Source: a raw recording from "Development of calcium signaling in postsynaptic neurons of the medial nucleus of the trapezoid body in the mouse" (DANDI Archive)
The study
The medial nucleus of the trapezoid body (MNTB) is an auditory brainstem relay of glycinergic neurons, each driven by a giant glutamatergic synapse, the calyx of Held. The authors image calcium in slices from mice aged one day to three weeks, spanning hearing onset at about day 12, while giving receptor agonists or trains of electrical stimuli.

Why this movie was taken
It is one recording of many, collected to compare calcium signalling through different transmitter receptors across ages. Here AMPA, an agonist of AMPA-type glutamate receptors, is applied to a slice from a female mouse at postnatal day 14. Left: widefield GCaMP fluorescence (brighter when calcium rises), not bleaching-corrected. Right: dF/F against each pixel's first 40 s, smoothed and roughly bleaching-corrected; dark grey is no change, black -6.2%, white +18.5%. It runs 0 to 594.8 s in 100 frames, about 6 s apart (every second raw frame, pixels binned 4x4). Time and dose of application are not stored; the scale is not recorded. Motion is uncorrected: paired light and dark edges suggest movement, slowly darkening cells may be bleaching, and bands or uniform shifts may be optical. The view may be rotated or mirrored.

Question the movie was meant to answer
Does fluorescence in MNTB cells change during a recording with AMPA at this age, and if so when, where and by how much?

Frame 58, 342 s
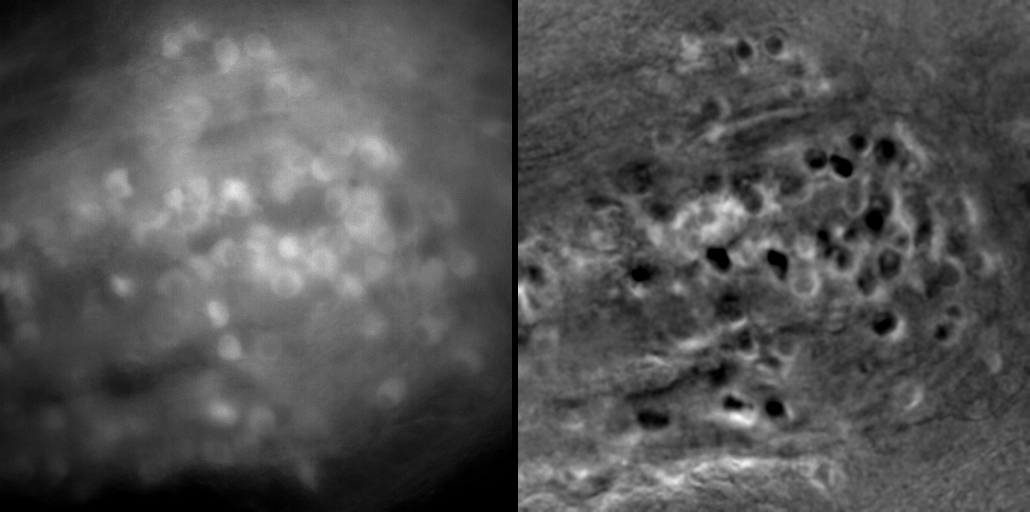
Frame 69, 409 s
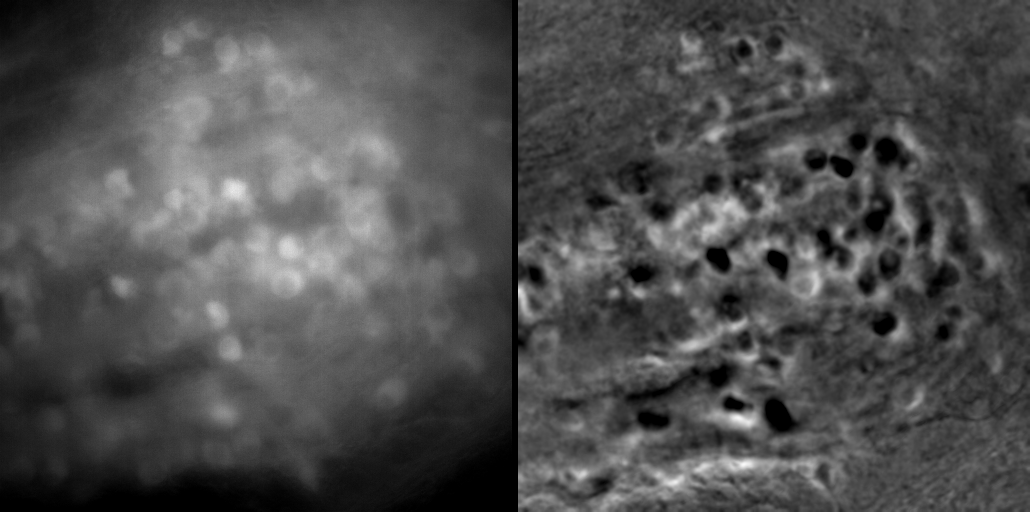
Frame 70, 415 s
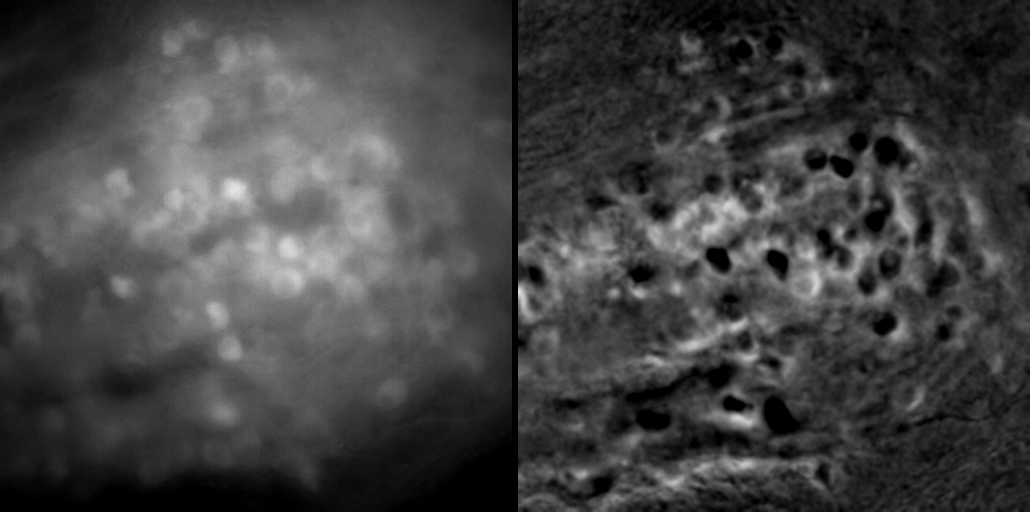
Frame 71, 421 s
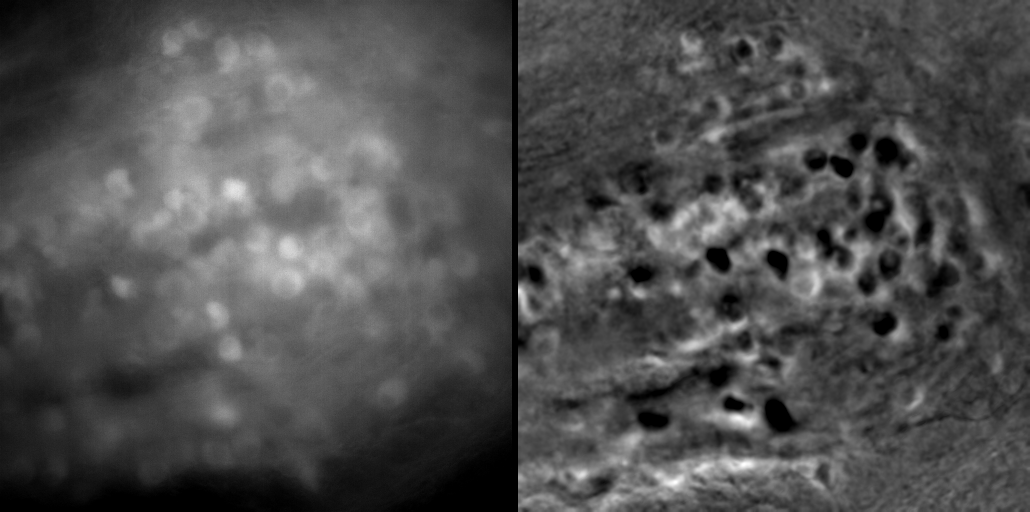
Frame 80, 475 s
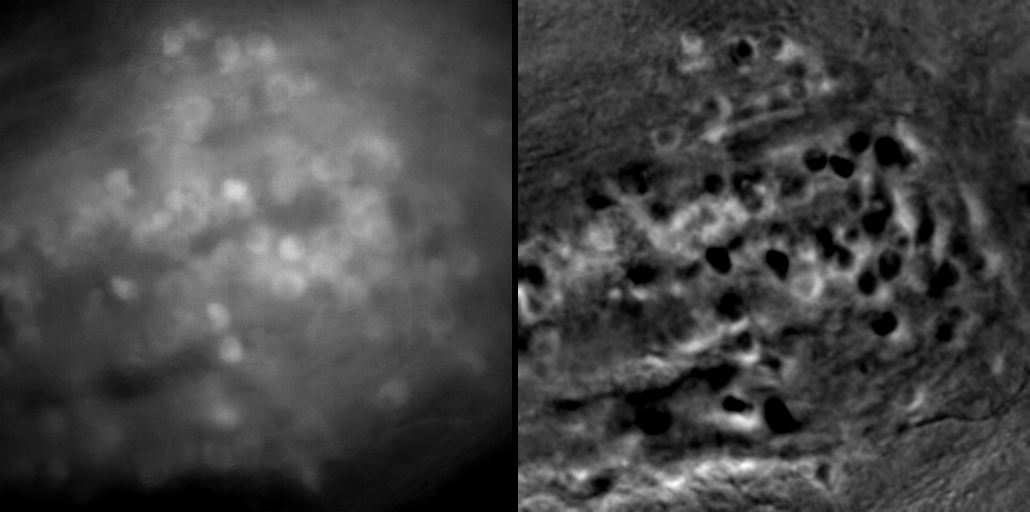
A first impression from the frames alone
Two neighbouring somata lose fluorescence one after the other, each over about a minute. Frames: in one cell the dark area spreads over its light crescent from about 354 s and fills the soma by 385-397 s (about 12% local loss by 409 s). The second, flat-topped body rounds out and enlarges from about 427 s, with about 10% loss by 475 s. Tissue between and around them changes far less, and the losses do not reverse when the optical bands do. Inference: a discrete, cell-autonomous event such as membrane failure with indicator leak, abrupt swelling or acidification is possible. Glutamate-agonist injury is known in other neurons, but death is not shown. A local focus or tissue deformation could mimic it.

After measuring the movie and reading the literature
Two neurons lose fluorescence abruptly during AMPA recording
In one AMPA recording, 2 of 57 measured neurons in a mouse brainstem slice lost nearly all their fluorescence above background within about a minute each and did not regain it, which could mean that injured cells leaked their indicator, but neither leakage, cell death nor a role for the drug was tested.

No test of death, leakage or agonist dependence exists in these data: no viability dye, second channel, z-stack, vehicle or receptor block. What can be shown is a pattern of fluorescence loss in 2 of 57 cells of one AMPA movie.

Most cells brighten from about 156 s. Near the lower margin, one neuron's contrast against its surround then falls from 188 units at 342 s to 28 at 384 s, and a second falls from 79 at 408 s to 4 at 438 s. Frame noise is 3-4 units. Neither recovers. Lamp steps at 306 and 415 s move cell and surround alike and are not the cause. The pair are 128 px apart, and the cell between them fades slowly, so nothing shows that one event led to the other. The second body's apparent growth is display clipping. They are the steepest falls only after 300 s; earlier, several cells fell as steeply from their response peaks.

In the first cell, light is lost as a compact disc with no bright surround. Moderate defocus should produce that surround. Very wide blur would not, and its simulated profile resembles the measured one, so focus is unlikely rather than excluded. The cell became rounder beforehand, but its peak fell as its diameter grew from 20.4 to 24.7 px, which blur could also give. The second cell was out of focus throughout.

One of 49 neurons in the NMDA slice from the same mouse falls from 326 to 27 units in 18 s while neighbours stay bright. It too was blurred, and its surround brightened over the same frames. None of four other AMPA movies had a convincing case, with a detector that also missed the second cell here.

The best explanation is that individual injured neurons swelled and lost their indicator through a failing membrane; about 55% for the first and 40% for the second. Earlier injury is plausible, since bright unresponsive neurons mark damage in acute slices, but about 17 other unresponsive cells did not drop this way, and neuropil light may hide small responses. Acid quenching, and slicing damage unrelated to AMPA, remain open.

The source paper averages 8-12 in-focus cells; the passages read do not report such losses. Individual neurons losing fluorescence as a sign of death is established in PMC12034461. What is left is a small case in another nucleus and a caution: late falls in such traces need not be calcium recovery.

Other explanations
1. Focus or local tissue movement (about 20% for A, 35% for B). For: drift of about 4 px overall and 6 px in this corner; sharpness falls to about 0.69; simulated very wide blur (sigma 24 px) gives a loss profile close to A's, with almost no bright ring. Against: moderate blur (sigma 4-16) gives a positive ring that is absent, drift shows no step at either time in the sampled frames, and so sudden and wide a blur of one cell while neighbours hold would be odd.
2. Acid quenching, or calcium falling very low, with indicator retained (about 20%). Not testable without a second channel. Contrast ending below the surround fits loss but does not prove it.
3. Bleaching (under 3%): too abrupt and local.
4. Lamp steps, bands or display (under 2%): the 306 and 415 s steps hit core and ring alike.
5. Ordinary decay of an AMPA response (about 5%): both cells end below baseline, but a masked response cannot be wholly excluded.

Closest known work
PMC12034461 (opened, passages) is nearest: individual neurons expressing mRuby/GCaMP6s lose fluorescence ('quenching'), used as a readout of death, one swelling first. It differs in using hippocampus and neocortex, oxygen-glucose deprivation or hypoxia-ischaemia, hours to weeks, and a calcium-insensitive reporter. What is left as new here is only the setting and the minute-scale time course: 2 cells in an MNTB slice recorded with AMPA.
PMC11232372 (opened, passages): bright, unresponsive GCaMP-filled neurons and propidium-iodide-positive cells in acute neonatal neocortical slices; no abrupt loss in the passages read.
PMC11423184 (opened, passages): EGFP neurons swell in acute slices under veratridine, with later death; single-cell fluorescence loss not described in passages read.
PMC3758302 (abstract only): cortical neurons stiffen under excitotoxic agonists before bleb damage; no fluorescence loss in the abstract.
PMC13679670 (source, opened): same preparation; loss not reported in passages read.

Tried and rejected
Defocus: blur at five widths. Sigma 4-16 does not match A's profile; sigma 24 comes close, so defocus is made unlikely, not excluded.
Leak halo: two-frame differences at 20-28 px show no rise for A or B; around B this zone fell by up to 11 units, as blur predicts.
Cell-to-cell spread: rejected, as two events 128 px apart cannot establish a sequence.
Prior injury from brightness: brighter cells ended with lower relative contrast (Spearman -0.36, p 0.006), but brightness against response was not significant (-0.23, p 0.09).
Automatic step search over six movies: A, one NMDA cell and one rejected hit; B missed. It was not rerun with looser criteria.
Population contrast loss mixes defocus, neuropil light and bleaching and was not used as evidence.
Could the excerpt have made it? The movie keeps 1 of 2 frames, bins pixels 4x4, is 8-bit and uncorrected for motion. These coarsen timing to 6 s and could hide a brief halo, but cannot create a fall lasting several frames in one soma. The dF/F panel's clipping did create B's apparent growth. Widefield imaging collapses depth, so a cell moving out of focus remains the main way to imitate a loss.

